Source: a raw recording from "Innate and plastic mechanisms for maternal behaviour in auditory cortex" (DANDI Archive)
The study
The authors image calcium in excitatory or inhibitory neurons of the auditory cortex of female mice while playing pure tones, recorded pup distress calls, and calls morphed to be faster or slower. They ask how much of the cortex's sensitivity to pup calls is innate, and how experience with pups and oxytocin shape it.

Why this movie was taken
Mouse NV84 (C57BL/6) is a pup-naive virgin never co-housed with pups, a control for hearing calls under the microscope on three consecutive days; this is day 2. In vivo two-photon imaging of a calcium indicator (type not recorded) in excitatory neurons; a cell brightens as calcium rises with firing. Pup calls with changed inter-syllable intervals were played; the file label includes j5b, listed as a prototypical call. Sound times are not stored, so no change can be tied to a sound. One grey panel, 232 frames about 0.26 s apart, 0 to 59.14 s, excerpted from raw frames 463-696 of 1620. Running mean of 3 frames (0.8 s), slight smoothing, fixed contrast, enlarged 1.5-fold; brief events are blurred in time. No motion or bleaching correction; scale not recorded; the view may be rotated or mirrored.

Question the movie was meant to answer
Which excitatory cells, if any, change brightness during the recording, when, and for how long?

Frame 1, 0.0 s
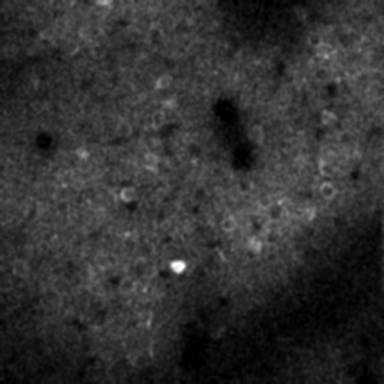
The excitatory neurons of this patch of auditory cortex sit in a dense felt of dendrites and axons, the neuropil, whose pooled indicator gives the diffuse glow between cell bodies. Several somata appear as thin rings because the indicator fills the cytoplasm but is largely kept out of the nucleus, as expected of healthy expressing neurons. Blood vessels carry no indicator and absorb light: the elongated gap near the centre and the round one to its side are probably vessels cut obliquely and end-on, while the broad dark areas at the margins are probably shadows of larger surface vessels.

When such a neuron fires, voltage-gated channels admit calcium, and the soma brightens within a fraction of a second, then fades over about a second or more as calcium is pumped out. In other work, excitatory cells in this cortex respond sparsely to sounds; here the question is which ones respond in a pup-naive virgin hearing calls with altered syllable timing.

Most cells now look dim, consistent with low resting calcium. One compact soma is far brighter and lacks a dark nucleus. It could be firing, or be an overfilled, unhealthy cell with chronically high calcium; only its change over time can tell.

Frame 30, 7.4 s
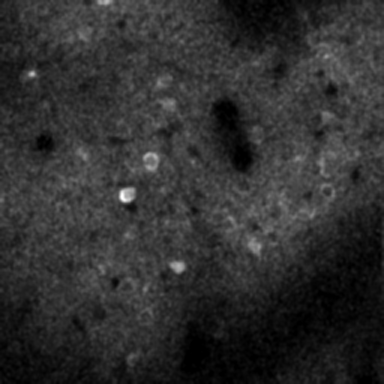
Individual excitatory neurons fire in separate bouts over a neuropil whose calcium rises and falls as a whole. The diffuse glow swells by roughly a tenth across the field near 0.5 s and again near 3.9 s, each time settling within about two seconds. In other cortex such coherent neuropil signals reflect pooled axons and dendrites of many cells (PMC5519560), so a shared input or slight tissue movement probably lies behind them.

The compact bright soma fades by 2.6 s, partly recovers and peaks again near 6.1-6.4 s, then dims. Its calcium therefore rises and is cleared, which argues against a dying cell with permanently high calcium, although its filled nucleus remains unexplained.

A ring-shaped neuron nearby stays dim until 3.6 s, is bright by 4.9 s and brightest at 6.1 s, and has only partly faded at 7.4 s. A rise lasting this long suggests a burst or repeated spikes adding calcium faster than pumps remove it. As it fades, a second ringed soma close by brightens, and a small spot, perhaps a bouton or dendrite, lights up far from them.

The tissue does not shift and most somata hold steady, so movement is an unlikely cause of these cells' changes. Whether calls or spontaneous activity drove them cannot be told.

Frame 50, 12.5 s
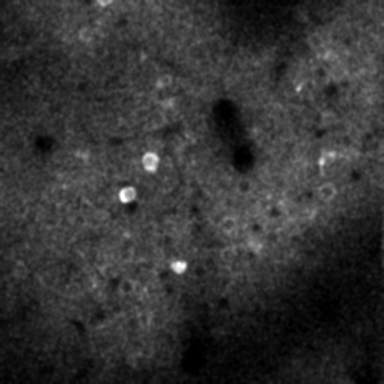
The same three excitatory neurons clear their calcium and then fire again almost together. The two ringed somata fade to dim outlines by 10.8 s, the second after a small further rise at 8.2 s. The compact soma sinks almost to neuropil level, so overfilling with chronically high calcium is now very unlikely. Its missing nucleus may simply mean that the focal plane grazes the cell above or below it.

By 11.8 s both ringed cells have rebrightened, the second to its strongest level yet, with a short stub below it that is probably the base of a dendrite. A jump this large suggests a burst of spikes. It is already fading at 12.5 s, when the compact cell flares while the first ringed cell stays bright.

A curved profile far from them, perhaps a soma edge or dendrite, also brightens, but most neurons stay quiet. Clustered onsets could reflect shared input, from a call or from spontaneous network activity, or chance.

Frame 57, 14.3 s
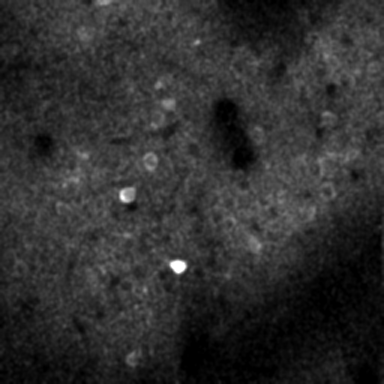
The whole patch takes part in a brief surge of calcium while a few excitatory neurons carry the strongest signals. The neuropil brightens across the field by about 10-20%, peaks at 13.1 s and is nearly back to baseline by 14.3 s. Several weak somata rise with it or just after, including two in the lower tissue and one near the opposite margin. The tissue stays in place and steadily bright somata gain little, so a common input to many axons and dendrites is more likely than movement or a change in illumination; whether a call supplied it is unknown.

Within this surge the two ringed neurons part ways. The second falls from a bright soma to a thin ring by about 14 s without a visible renewed rise, fitting extrusion and buffering, plus the indicator's own unbinding, after a burst has ended. The first dims until 13.3 s, then partly recovers, so it probably fires again before its calcium is cleared. The compact soma also dips near 13.3 s, then climbs to its brightest level in this stretch, suggesting new spikes on leftover calcium.

A fainter soma above them brightens by 13.1-13.3 s along with a thin process, probably a dendrite, then fades. The distant curved profile also dims. Strong firing is confined to a few cells, but the surge beneath it is shared.

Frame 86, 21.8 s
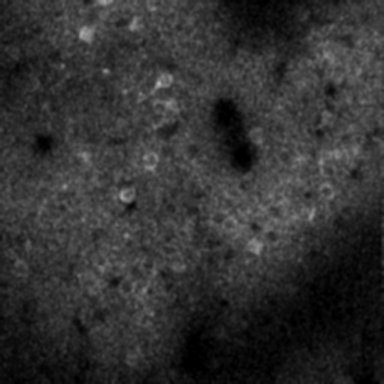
Activity shifts to a new pair of excitatory neurons as the compact cell goes quiet. Its soma drops sharply by 15.6 s, then fades slowly almost to neuropil level by about 20 s. The long tail probably reflects a large calcium load cleared after a strong burst, perhaps prolonged by a few late spikes.

Two neighbouring somata far from it, dim at 15.6 s, are both bright at 16.9 s, sink by 19.2 s, flare again at 20.5 s and are fading at 21.8 s. Rising together twice suggests shared input or connectivity more than chance, though whether calls supplied that input is unknown.

The second ringed cell instead peaks at 19.2 s, when this pair is low, so a focus shift cannot easily explain both. The first ringed cell loses most of its signal by 15.6 s and stays modest. At 21.8 s, a soma with an attached process, probably a dendrite, brightens nearer the pair, while most neurons remain quiet.

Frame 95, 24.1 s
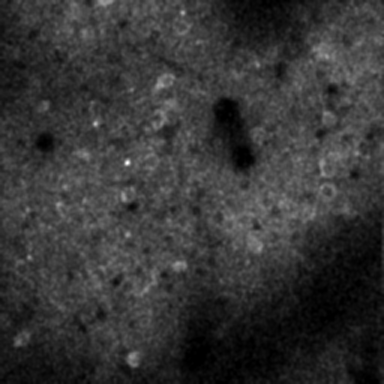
The compact neuron fires again as the tissue enters another shared surge of calcium. Its soma, dim at 21.8 s, peaks at 22.5 s, then decays slowly and is still raised at 24.1 s; this fast rise and slow fall suggests a brief burst. A row of small spots lights up below it at the same moment, probably a beaded axon or dendrite. The matched timing would fit a process of that cell or one sharing its input, but no visible link joins them.

The earlier pair clears its calcium; its brighter member fades to a faint ring by 24.1 s. The soma with the attached process peaks near 22.0-22.3 s and loses its signal within about half a second, its process along with it. Another soma near the lower margin brightens from 23.0 s and stays up, suggesting continued spiking.

The neuropil swells modestly near 22 s, dips at 23 s, then brightens by about 10-20% across the field by 24.1 s. Several spots and faint somata appear together then, while the first ringed cell drops. The tissue moves by less than a pixel and does not settle into another plane, so movement may explain part of this synchrony, but a shared input to many processes probably explains more.

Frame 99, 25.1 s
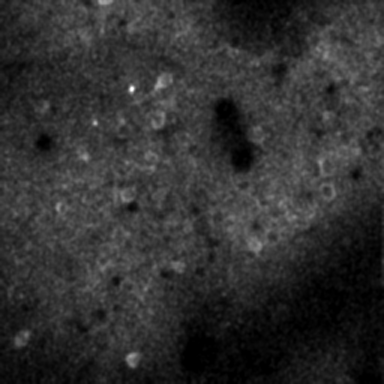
One excitatory neuron and its process light up together near the crest of the neuropil surge, then dim quickly, as if a short burst of spikes had carried calcium entry from the soma into a dendrite. This is the soma with the attached process that had flared briefly near 22 s. It brightens by 24.3 s, peaks at 24.6 s and is back near its starting level at 25.1 s. Its tapering process, probably a dendrite, rises and falls with it, without a clear lead. A loss this abrupt is faster than the slow decays seen earlier, and the tissue moves slightly, so movement through focus may have shaped part of this event.

The field-wide glow that peaked at about 24.1 s is already fading by 25.1 s. Two somata near the lower margin reach their brightest levels near 24.6-24.8 s, so several weakly active cells share this period.

Tiny compartments change on their own schedules. A spot beside the process appears at 24.3 s, strengthens and is brightest as the soma fades, while another farther away dims from 24.6 s and disappears. These could be boutons or dendrites cut across, brightened by local calcium or moving through focus; neither visibly joins the soma. Most other somata stay quiet.

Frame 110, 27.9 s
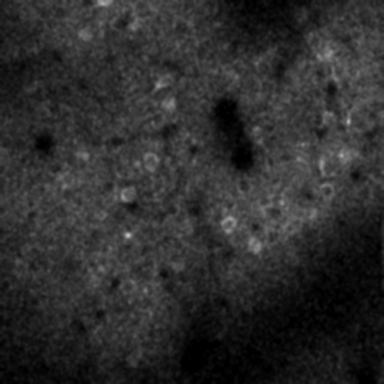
Firing passes through the excitatory neurons in short, overlapping turns, and a pair seen earlier is active together for a third time. Two somata in the lower part of the tissue clear their calcium over about 1.5 s, one almost vanishing and the other sinking to a faint outline, as expected once spiking stops. Meanwhile the two neighbouring somata near the opposite margin, which had risen together near 17 and 20 s, brighten again from about 25.6 s. Both are bright at 26.6-26.9 s, then drop by 27.4 s. Three joint events make shared input or connectivity more likely than chance, although their sizes differ from event to event. A ringed soma below the elongated vessel then brightens between 27.4 and 27.9 s, alongside a thin process and spots in a separate area.

Small compartments switch faster: the spot beside the earlier process fades by 26.1 s, a second peaks at 25.6 s and is gone by 26.6 s, and a third flares at 27.9 s. These are probably boutons, dendrites in cross-section or the edges of cells lying out of focus.

The ringed soma below the earlier active cell disappears as a soma just above it appears; a slight focus shift could cause such a swap. The neuropil is back at its quiet level.

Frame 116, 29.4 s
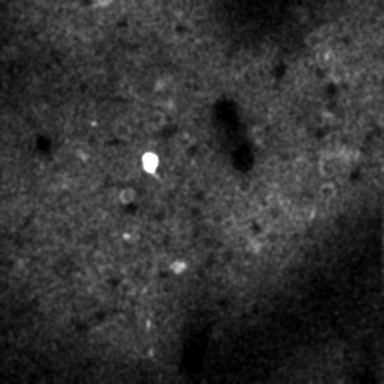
The second ringed neuron, active near 8 and 12 s, fires the strongest burst of this stretch, probably a rapid train of spikes. Its soma goes from a dim ring at 27.9 s to a bright ring at 28.4 s and exceeds the display range by 28.9 s, with only a hint of decline at 29.4 s. Frame averaging smears the onset, so the true rise may be faster. The tapering stub seen on it earlier, probably a proximal dendrite, lights up from 28.4 s. The first ringed neuron just below barely changes, which argues against a focus shift.

The nucleus is still visible at 28.7 s and then vanishes in glare. Saturation, with some nuclear signal or out-of-focus light, can therefore hide it, so the compact soma's missing nucleus need not reflect the focal plane.

The ringed soma below the elongated vessel clears its calcium by about 28.9 s. The small spot peaks near 28.2-28.4 s and is already fading while the burster is saturated. From 29.2 s the compact neuron fires again, and the same row of spots below it lights up at the same time, as it did at 22.5 s. This repeat strengthens the idea that the row is one of its processes or shares its input. The neuropil begins another field-wide rise.

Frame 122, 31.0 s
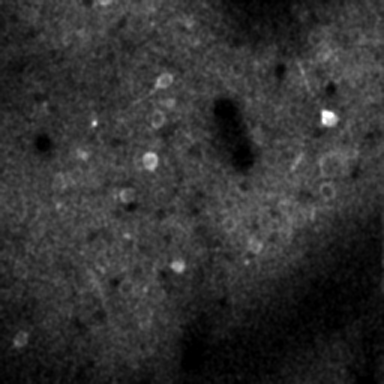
The second ringed neuron clears the calcium of its strong burst while the patch passes through another shared surge. Its soma stays saturated through 29.7 s, then falls steadily, but is still raised at 31.0 s. Its process has almost gone by 30.5-31.0 s, ahead of the soma, as expected where a thin dendrite extrudes calcium faster, though saturation hides the soma's early decline and exaggerates the lead. A paler centre returns from about 30.0-30.2 s, supporting the idea that saturation had hidden the nucleus.

The neuropil brightens by about 10-20% across the field, peaks near 29.7-30.2 s and is fading at 31.0 s. The compact neuron peaks within this surge and fades more slowly than its row of spots, which largely disappears by 30.2 s.

Other excitatory cells then take over. The upper ringed soma with the long process brightens from 30.5 s, and the process, probably a dendrite, becomes clearer by 31.0 s. Across the vessel, another soma flares at 30.7 s and nears saturation at 31.0 s, probably a fresh burst. Thin processes and other ring outlines sharpen at the same time; shared activity could light them, and a small focus shift remains possible although the tissue does not visibly change plane.

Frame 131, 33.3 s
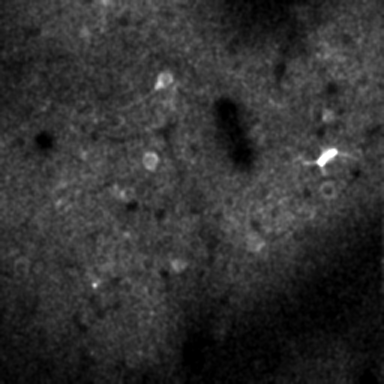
One neuronal process or small cell body takes in calcium abruptly beside the steady ringed soma across the vessel. It occupies the site of the curved profile that glowed weakly near 12.5 s. Only faint outlines lie there through 32.5 s; by 32.8 s two hot spots joined by a bright shaft appear, and by 33.3 s the whole elongated body is saturated, with thin branches from both ends and below. Its shape suggests a thick dendritic branch point or a cell cut obliquely. The jump comes within about a quarter of a second, before the tissue begins to change plane near 33 s, and the ringed soma below hardly changes. Calcium entry, from a burst invading the dendrites or a local dendritic event, therefore explains its onset better than focus.

The active soma above it, on the same side of the vessel, stays near saturation until about 31.2 s, then clears its calcium over about 2 s. The second ringed neuron rebrightens by 32.3 s, probably firing again before full clearance, and fades by 33.3 s as the upper ringed soma brightens. The compact cell gives a small flare near 32.8 s.

The straight processes and weak outlines vanish by 31.7 s as the neuropil surge ends, so they may have been lit by shared activity rather than by refocusing.

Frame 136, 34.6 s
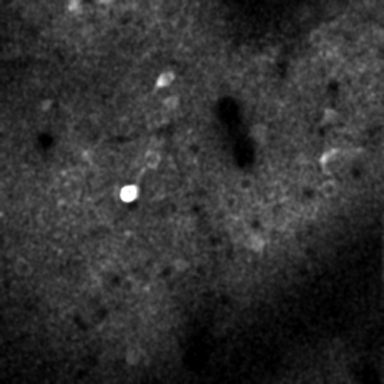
The first ringed neuron, active near 6 and 12 s and dim since, now fires its most powerful burst so far. Only patchy faint signal marks its site at 33.3 s; a clear ring appears by 33.8 s, saturates by 34.3 s and has almost lost its dark nucleus by 34.6 s, again showing that glare can hide it. Its process, probably a dendrite, becomes visible from 34.1 s and passes close to the second ringed neuron, but this does not show a connection. The imaged plane moves slightly between 33.0 and 33.5 s, then holds while this soma climbs to saturation, so calcium entry is the main cause.

Other neurons are clearing theirs. The elongated body across the vessel falls from saturation to a thin curved remnant between 33.3 and 34.6 s. The plane is nearly steady from 33.5 s, so this is mostly calcium removal, quick enough to fit a thick dendrite or small cell.

The upper ringed soma peaks near 33.8 s, then its process fades well ahead of it. A soma at the tissue's upper margin starts to brighten from about 34 s. A cluster of small spots, probably boutons or dendrites, lights by 33.5 s and is nearly gone by 34.6 s; refocusing may have helped reveal it.

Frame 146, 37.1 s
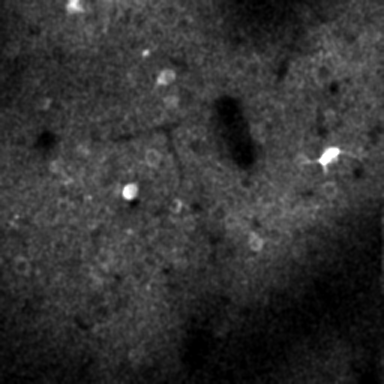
The first ringed neuron sustains its high calcium, probably by continued firing. It is at or near saturation from 34.6 to 36.6 s and slightly paler at 37.1 s, whereas its process has almost gone by 35.3-36 s.

Across the vessel, the elongated body reappears by 35.1 s as the same two joined hot spots, then swells to saturation with branches by 36.6-37.1 s. The imaged plane drifts further until about 35.5 s, and thin dark branches, probably capillaries, sharpen over that interval, so refocusing may have helped its first return. From 36 s the plane holds steady, yet the body still brightens by about half. A second calcium burst is therefore the better explanation of its return to saturation.

Other changes run on different schedules. A small spot above the upper ringed soma, probably a bouton or dendrite in cross-section, peaks near 36.4-36.6 s. The upper ringed soma rebrightens at the same time and then both dim, while the soma at the tissue's upper margin continues to brighten and peaks near 36.4 s. A crescent-shaped soma also emerges by 36.4 s, perhaps partly through refocusing. The second ringed neuron stays a faint ring, so its neighbour's prolonged activity does not visibly recruit it.

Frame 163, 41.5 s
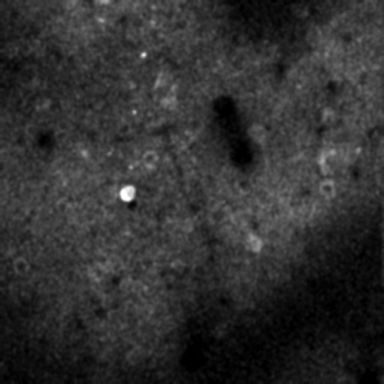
One excitatory neuron, the first ringed cell, holds very high calcium while most of its neighbours stay dim. The slight paling at 37.1 s was not the start of clearance: the soma is saturated again by 38.9-40.5 s and only somewhat paler at 41.5 s. About seven seconds near the display limit suggests repeated firing that outpaces calcium extrusion. Slow clearance of a very large load could contribute, but saturation hides individual bursts.

The elongated body across the vessel shrinks to two hot spots at 37.9 s, partly regains its branches at 38.7 s, then fades to a curved remnant by 40.7 s. The imaged plane holds nearly still from 36 to 40 s, so the fall, recovery and fall again are mostly calcium rising and being cleared, as in repeated short bursts. The plane starts to move back after 40 s and can explain only the last of the loss. A faint ring beside the vessel sharpens over the same period, probably by refocusing.

The upper-margin soma stays bright until 39.4 s and is nearly gone by 41.5 s, probably clearing its calcium, though the returning plane may contribute. A spot in the lower tissue flares near 39.2-39.4 s and vanishes by 39.9 s.

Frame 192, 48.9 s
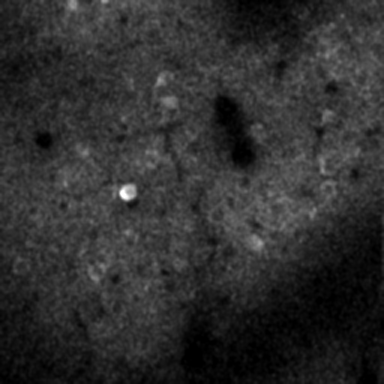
The upper ringed neuron fires a strong burst, and another cell briefly lights up its whole branching tree. The first rises from a faint patch after 42.5 s to a peak near 43.3 s with a long process, probably a dendrite, which falls to about a quarter by 44.0 s while the soma keeps half its signal. The soma then rises again slightly near 45.3 s, suggesting a few more spikes, before fading by 46.6 s. Its dim neighbour changes little.

The other cell shows only faint fragments at 45.1 s, then a soma and several dendrites peaking at 46.1-46.3 s, and is gone by 47.6 s. The imaged plane is nearly steady by then, so spikes back-propagating into the dendrites are the likelier cause, though refocusing may have helped reveal the tree.

The first ringed neuron loses more than half its rise by 44.0 s, recovers within about a second, sinks again near 47.1-47.6 s and recovers by 49 s. It is still strongly bright near 43 s, when the plane is almost back to its early position, so focus does not create its high signal; renewed bursts probably do. The upper-margin soma peaks near 44.0 and 47.9 s, when the ringed cell is low. The plane does not follow this alternation, so it is probably activity, perhaps by chance.

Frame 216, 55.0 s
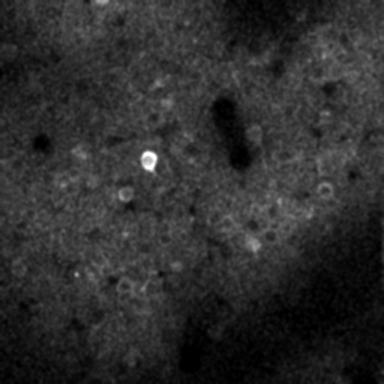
The second ringed neuron fires two strong bursts as the first, just below it, finally clears much of its calcium. The upper cell, nearly silent since about 33 s, goes from a faint patch at 48.9 s to a thin ring at 49.9 s, then reaches saturation at 50.9-51.5 s with its tapering process, probably a proximal dendrite. It stays very bright at 52.0 s as the process weakens, fades to a modest ring by 54.0 s, then brightens sharply again by 55.0 s, so new spikes probably arrive before the first load is fully removed. The neuropil hardly changes during either burst, so this cell fires without a visible field-wide surge.

The lower soma peaks once more near 49.4 s, drops between 49.9 and 50.9 s, then declines slowly to a dim ring. This probably ends its long firing, and argues against permanent overload. The plane moves back toward its early position during the steep part of the fall, so focus may sharpen it, and the neighbour's simultaneous rise makes inhibition conceivable. Yet the lower cell neither recovers as its neighbour fades nor drops sharply at the second burst, favouring independent activity. A small spot, perhaps a bouton or dendrite, appears far below at 53.0 s; most somata change little.

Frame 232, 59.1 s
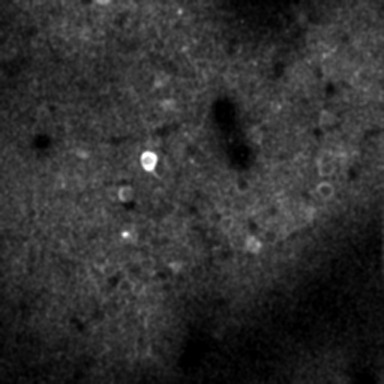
The second ringed neuron clears its calcium and then fires a third strong burst. Its soma loses much of its brightness by 55.8 s and sinks to a thin ring by 57.1 s. It stays there at 57.9 s, then is bright by 58.4 s and close to the display limit by 58.6-59.1 s, when its thin process, probably the proximal dendrite, is clearest; the ring keeps its paler nucleus. The tissue barely moves by 58.4 s, so focus alone cannot explain the jump. The three bursts begin roughly 4 s apart, which could reflect repeated input or intrinsic rhythm; call times are unknown. The neuropil shows no surge of the kind seen earlier.

The first ringed neuron just below stays dim throughout, strengthening the view that its long firing has ended and that the two cells are independent.

A small spot farther below flares by 57.9 s, before the burst, peaks near 58.4 s with a rounded halo beside it, and is fading at 59.1 s. The same spot stayed faint through the bursts at 51 and 55 s. Its lead and its silence then suggest a different neuron, probably one whose soma is only grazed by the focal plane. Focus shifts slightly by 59.1 s, so weaker changes then are uncertain; most somata remain quiet.

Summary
Excitatory neurons admit calcium through voltage-gated channels when they spike, brightening the indicator, then clear it over one to several seconds. In this patch of auditory cortex, a few cells fired strongly in turns while most stayed quiet. Three of them returned repeatedly. The compact soma was active at 0-2, 4-7 and 12-16 s, and again near 22.5 and 29.7 s. The first ringed neuron fired near 6, 12 and 14 s, then stayed high from 34 to about 50 s, with two dips to less than half. The second ringed neuron, just above it, fired near 8, 12, 29 and 32 s and burst again near 51, 55 and 58.4 s. A pair near one margin rose together near 17, 20 and 26.7 s. Beneath these cells the neuropil brightened across the whole field by roughly 10-20% near 0.5, 4, 13, 24 and 30 s, for about two seconds each time. Dendrites often dimmed before somata, as their larger membrane-to-volume ratio predicts, but not in every event, and somatic saturation exaggerates the lead. The focal plane shifted near 33-42 s, only partly returning before 50 s; it affected weak outlines more than the strong events, and the branched body across the vessel rose before the shift and fluctuated while the plane was steady.

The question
The movie answers this partly. It clearly shows a sparse set of excitatory cells changing brightness. The compact soma is bright at 0 s, almost gone at 21.8 s and bright again at 29.4 s. The second ringed neuron saturates at 29.4 s, is a faint ring at 37.1 s and is bright again at 59.1 s; its bursts last about 1-3 s. The first ringed neuron is dim at 29.4 s, bright at 37.1 s and dim at 59.1 s, a high period of roughly 16 s that is probably several bouts. Exact onsets and durations are limited by averaging, saturation and focus shifts. Without sound times, no event can be called a response to pup calls, and nothing can be said about innate sensitivity or experience.

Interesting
1. The neuropil surged field-wide at irregular intervals in the first half, and the compact cell often fired with the surges, whereas the second ringed neuron's late bursts came without one. Similar surges occur in other recordings of this mouse. Coherent neuropil signals in visual cortex reflect many axons and dendrites and depend on brain state (PMC5519560), and tones can trigger whisking with subtle body twitches in mice (PMC13326863), so sound, arousal and movement are all candidates. I am confident of the surges, not of their cause. Aligning them with stimulus times and video of the animal would test this.

2. The first ringed neuron stayed high for about 16 s and then recovered. Repeated firing is likely, because it dipped and rebounded while the plane held still and remained bright when the plane had almost returned, but slow clearance or unusual excitability could contribute. The recovery argues against irreversible overload; the cell is dim for most of another recording from the same day. Targeted electrical recording with imaging at lower gain would separate these.

3. A small spot below these cells flared near 28.4 and 58.4 s, close to two bursts of the second ringed neuron, but led the later one and stayed faint during its bursts at 12, 32, 51 and 55 s. In another recording of the same tissue that day, the spot swells to a cell-like body and is bright when that neuron is silent, so it is probably the edge of a different neuron. A focal series through this site would confirm it.

